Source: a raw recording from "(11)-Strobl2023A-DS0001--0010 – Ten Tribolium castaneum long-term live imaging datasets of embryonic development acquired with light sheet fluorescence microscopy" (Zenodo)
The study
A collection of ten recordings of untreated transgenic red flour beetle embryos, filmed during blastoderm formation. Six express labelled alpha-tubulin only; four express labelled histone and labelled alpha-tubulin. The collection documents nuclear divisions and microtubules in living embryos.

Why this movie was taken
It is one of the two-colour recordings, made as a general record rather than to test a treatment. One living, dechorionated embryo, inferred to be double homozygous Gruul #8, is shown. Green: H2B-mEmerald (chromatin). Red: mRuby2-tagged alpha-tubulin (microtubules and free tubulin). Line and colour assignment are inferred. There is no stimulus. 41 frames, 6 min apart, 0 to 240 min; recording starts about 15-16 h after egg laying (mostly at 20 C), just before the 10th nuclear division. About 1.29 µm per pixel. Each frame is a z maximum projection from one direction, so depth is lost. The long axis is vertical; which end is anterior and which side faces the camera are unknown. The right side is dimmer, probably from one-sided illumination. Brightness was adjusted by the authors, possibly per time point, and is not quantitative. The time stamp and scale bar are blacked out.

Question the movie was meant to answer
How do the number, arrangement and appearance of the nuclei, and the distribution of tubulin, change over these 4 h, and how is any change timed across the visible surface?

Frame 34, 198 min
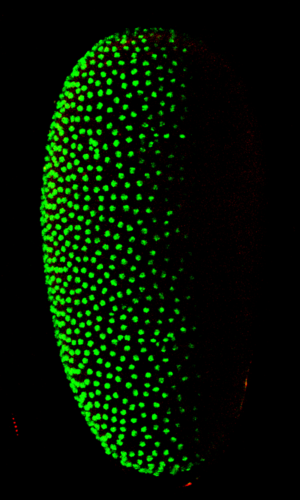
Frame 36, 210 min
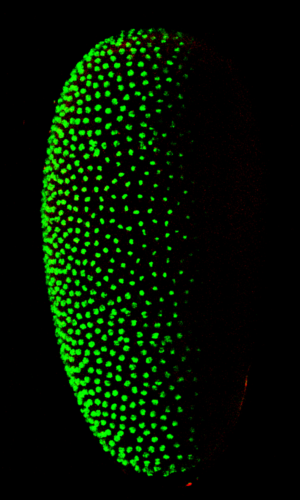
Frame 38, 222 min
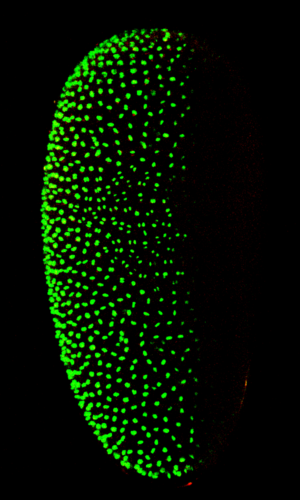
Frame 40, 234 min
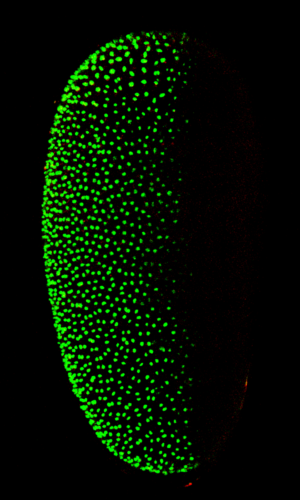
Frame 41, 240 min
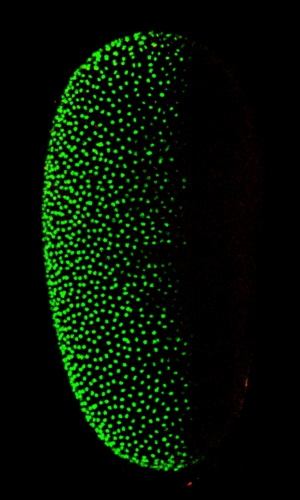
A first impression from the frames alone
The anaphase front does not spread at one constant speed: it is slow and steady toward the tubulin-rich pole, then both end zones split almost at once. Seen: the border between sister pairs and single plates moves toward the tubulin-rich pole by very roughly 45-50 µm per 6 min (222-228 and 228-234 min, judged by eye). The last cap there, about 80-90 µm deep, then divides within one interval. On the other side, a zone about a third of the egg long splits between 228 and 234 min, with divided nuclei at both its borders. The first division crossed nearly the whole surface in 6-12 min. Established: in early Drosophila, mitotic waves may reflect coupled Cdk1 activity or pre-existing timing differences, and apparent speed depends on the local timing gradient. Inference: a single constant-speed trigger wave fits poorly. A phase (sweep-like) wave, or several start sites on a graded clock, fits better. The timing spread also grows with cycle length, so this embryo may show the regime changing between cycles.

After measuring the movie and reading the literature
Beetle division wave may move at uneven speed
In one of four beetle embryos filmed, the last wave of nuclear divisions crept slowly towards one end of the egg while a broad zone at the other end divided within six minutes, although frames six minutes apart cannot fully rule out steady fronts meeting from two starts.

What could not be tested comes first. The movie has one frame per 6 min, as a projection, so the deciding measurement, a fine 3D timing map, is impossible, and nothing here reports Cdk1. The pattern is present in 1 of 4 embryos and did not repeat in the other 3.

In that embryo the 12th division starts as a mid-egg band and spreads both ways. In the central strip, daughters occupy y 164-292 at 222 min, 108-348 at 228 min and 84-460 at 234 min, with the upper edge near y 52 at 240 min. The upper border moves about 72, 31 and 41 um per interval. The lower border moves 41-72 um, then a zone of about 155 um (180 um along the surface) divides within the next interval. Counts, nuclear area and direct viewing agree.

Two parts of the first reading fail. The end zones do not split together: the tubulin-rich cap is still dividing in the last frame, after the lower zone has finished. And the upper front is slow but not steady.

Sampling could produce much of the jump. Some lower-tip nuclei already look split at 228 min, and two steady fronts meeting would each need only 80-97 um. I tested this with the distance between new daughters, about 7 um when fresh and 9.5 um six minutes later. At 234 min it is 9.3 um behind the old border and 7.7-8.0 um over y 345-435, nearly flat, where steady fronts predict older daughters beside the border. This favours near-simultaneous division. Against it, the marker scatters by about 1 um among older daughters, and the 8.5 um value near the tip fits a tip source. Curvature may also explain part of the slowing close to the upper pole.

A phase-like wave on a graded clock is the simplest account, at about 0.45; a trigger wave of variable speed, or several steady fronts, remain possible.

Among the others, DS0008 starts near its lower end with a second spot higher up, with border steps of about 150 and 110 um. DS0009 and DS0010 cross 196-279 um in one interval. In DS0007 the 11th division covers about 230 um each way within 6 min, so the upper front is slower in the 12th; a change of wave type is not shown.

The source paper names the waves only. In Drosophila, slowing with cycle is known and slope was reported constant. What is left is one beetle embryo with side-dependent speed.

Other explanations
(1) Constant-speed fronts from several sources, with the jump made by 6 min sampling. For: with sources at the band and the lower tip, each front needs about 80-97 um in 6 min, near the 72 um just before; the y 450 bin is older (8.5 um), as a tip source predicts. Against: daughters next to the old border should be about 9 um apart, but the y 360 bin is 8.0 um, and the upper front (31-41 um) still needs a different speed. As an account of the lower jump: 0.25-0.3. As one single speed everywhere: 0.1.
(2) Projection and curvature. Arc correction widens the lower step (155 to 180 um) but also enlarges the last upward step, so it could explain part of the upper slowing near the pole, not the 31 um step at y 108-84 (about 35 um of arc, estimated from a check/32 geometry). About 0.05 for the whole effect.
(3) Trigger wave or mechanical relay with locally varying speed. A moving border is present; not excluded. About 0.2.
(4) Segmentation, drift, saturation. Borders are plain by eye and agree by count, area and spacing; the dim right side was excluded. About 0.03.
(5) Uneven temperature, light or oxygen along the mounted embryo: not testable here.

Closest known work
Nearest opened paper: PMC3813724 (opened in part), Drosophila. Same: metaphase and anaphase fronts cross the syncytial blastoderm and slow with cycle (about 0.71 per cycle). Differs: fronts move in from near both poles and the slope is stated to be 'clearly constant across the embryo'. Left as new: one Tribolium embryo with side-dependent apparent speed in the 12th division, and start sites that vary between 4 embryos.
PMC9259616 (opened in part), cricket: synchrony declines and cycle duration covaries with local density; no two-speed front in the passages read.
PMC7314552, PMC7755385 (listings only): nuclei as pacemakers that set wave origin in Xenopus extract.
PMC3616919 (listing only): Drosophila waves from the poles.
PMC10602009 (opened in part): source, waves named only.
PMC6027435 (listing only) cites Deneke 2016 and Vergassola 2018 on Cdk1 waves; those were not available to open, so sweep-wave theory here is background knowledge. PMC6047830 (searched inside): no match.

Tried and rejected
Peak counts per band gave noisy fractions (above 1 or negative) and use frame 41 as the 'all divided' reference although the top cap is unfinished there, so they overstate completion at the top. A fixed area cut-off failed on the dim right side (x 160-185) and left rim; strips x 85-145 were kept. In DS0008 the area classes were unreliable in strip x 110-145, so counts were used. Area classes were too sparse for 10th-division fronts. Metaphase entry (area and aspect ratio) shows the same order but shares the 6 min sampling, so it is not independent. No constant-speed fit was made: 2-4 border points per side cannot support it. My first report gave 217-310 um for DS0009/DS0010; the borders in a check give 196-279 um, corrected here.

